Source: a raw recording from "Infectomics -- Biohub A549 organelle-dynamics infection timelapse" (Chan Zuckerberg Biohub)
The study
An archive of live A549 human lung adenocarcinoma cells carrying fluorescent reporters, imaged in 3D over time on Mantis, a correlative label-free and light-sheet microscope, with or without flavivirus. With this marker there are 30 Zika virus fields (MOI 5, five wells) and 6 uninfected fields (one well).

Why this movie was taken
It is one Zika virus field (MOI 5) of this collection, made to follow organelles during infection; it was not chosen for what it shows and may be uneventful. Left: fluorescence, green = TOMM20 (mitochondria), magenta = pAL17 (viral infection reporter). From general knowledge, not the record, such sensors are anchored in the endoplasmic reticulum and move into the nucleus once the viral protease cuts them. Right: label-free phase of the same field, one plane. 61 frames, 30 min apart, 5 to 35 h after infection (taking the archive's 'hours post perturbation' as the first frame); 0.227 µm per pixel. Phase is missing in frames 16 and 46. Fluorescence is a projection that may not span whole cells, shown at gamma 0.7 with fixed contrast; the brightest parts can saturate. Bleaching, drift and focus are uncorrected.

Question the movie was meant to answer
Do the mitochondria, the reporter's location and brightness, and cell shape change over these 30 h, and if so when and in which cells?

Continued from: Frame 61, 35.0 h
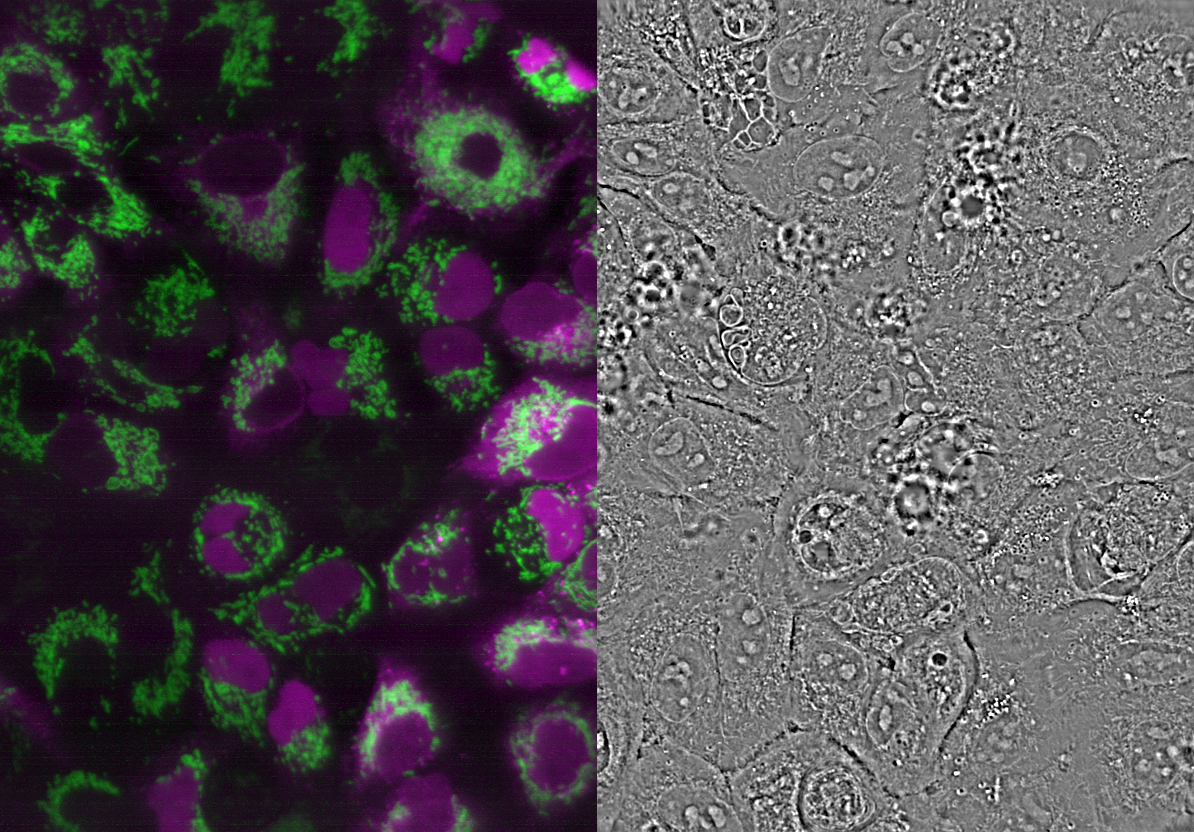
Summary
Zika virus replicates on the endoplasmic reticulum; its protease should free pAL17 to enter nuclei, while TOMM20 outlines a mitochondrial network that cells constantly remodel. From 5 to 10 h the A549 layer was largely healthy: cells migrated and divided, and a few carried TOMM20-lined rings. From about 10.5 h nondividing cells gained nuclear pAL17 and lost cytoplasmic signal, first the spindle-shaped and edge cells, then others; clearly nuclear patches rose from about 4 at 10.5 h to 16 at 14.5 h. Divisions stayed frequent, including two ordinary ones in the dark region at 17–18 h. From 15.5 h some bright nuclei became cleft or flattened beside clustered mitochondria. Cells died by blebbing singly from about 13 h, then three within two hours by 27.0 h; two poorly labelled sisters blebbed from about 31.5 h. A second group released reporter from 27 to 35 h, and two cells held clear vacuoles by 35.0 h. Timing differed cell by cell, even between sisters.

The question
The reporter's location changed most clearly. Nuclear pAL17 rose from below to two to five times the cytoplasm in the edge, spindle-shaped, compact, binucleate and long-mitochondria cells (about 10.5–19.5 h), and in the elongated upper cell, one lobed nucleus and some daughters later (27–35 h). Two uninfected fields never showed more than three such patches, though their cells divided and dimmed similarly, so protease cleavage fits; another infected field showed the same wave. Overall brightness more than halved in infected and nearly halved in control fields, as bleaching and dilution would. Mitochondria changed variably: rings from 5 h on, fragmentation in mitosis, and elongation near 31 h that shortened by 33.5 h. Cell shape changed through division, nuclear deformation and death. At least four dying cells (12.5, 19.5, 21.5 and 26.5 h) had clear release beforehand. Blebbed masses accumulated in infected but not uninfected fields, which supports a viral cause, though all controls come from one well.

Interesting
First, reporter release came before nuclear deformation in the spindle-shaped cell (release from 10.5 h, indentation at 15.5 h) and the edge cell (release from 11 h, indentation by about 23 h). A perinuclear replication compartment, which other work finds in most Zika-infected cells by 32 h [PMC10754076], could push the nucleus. I am fairly sure of the order, less of the cause: one lobed nucleus formed before release, and the binucleate cell had two nuclei by 7 h. Staining for double-stranded RNA, NS3 and lamin in these same cells would test it.

Second, mitochondrial rings persisted in two neighbouring cells and reappeared in daughters after division. I saw no such clusters in the uninfected areas I examined closely, but the rings preceded any reporter release, so virus, light and reporter expression all remain possible. Measuring membrane potential and scoring rings in all fields would help.

Third, the two sisters of one division differed: one nucleus filled with pAL17 from about 28 h while the other kept only a rim to 35 h. Unequal inheritance of viral replication sites or separate infection could explain this; I am confident of the difference, unsure of the cause. Viral RNA staining of sister pairs would distinguish them.

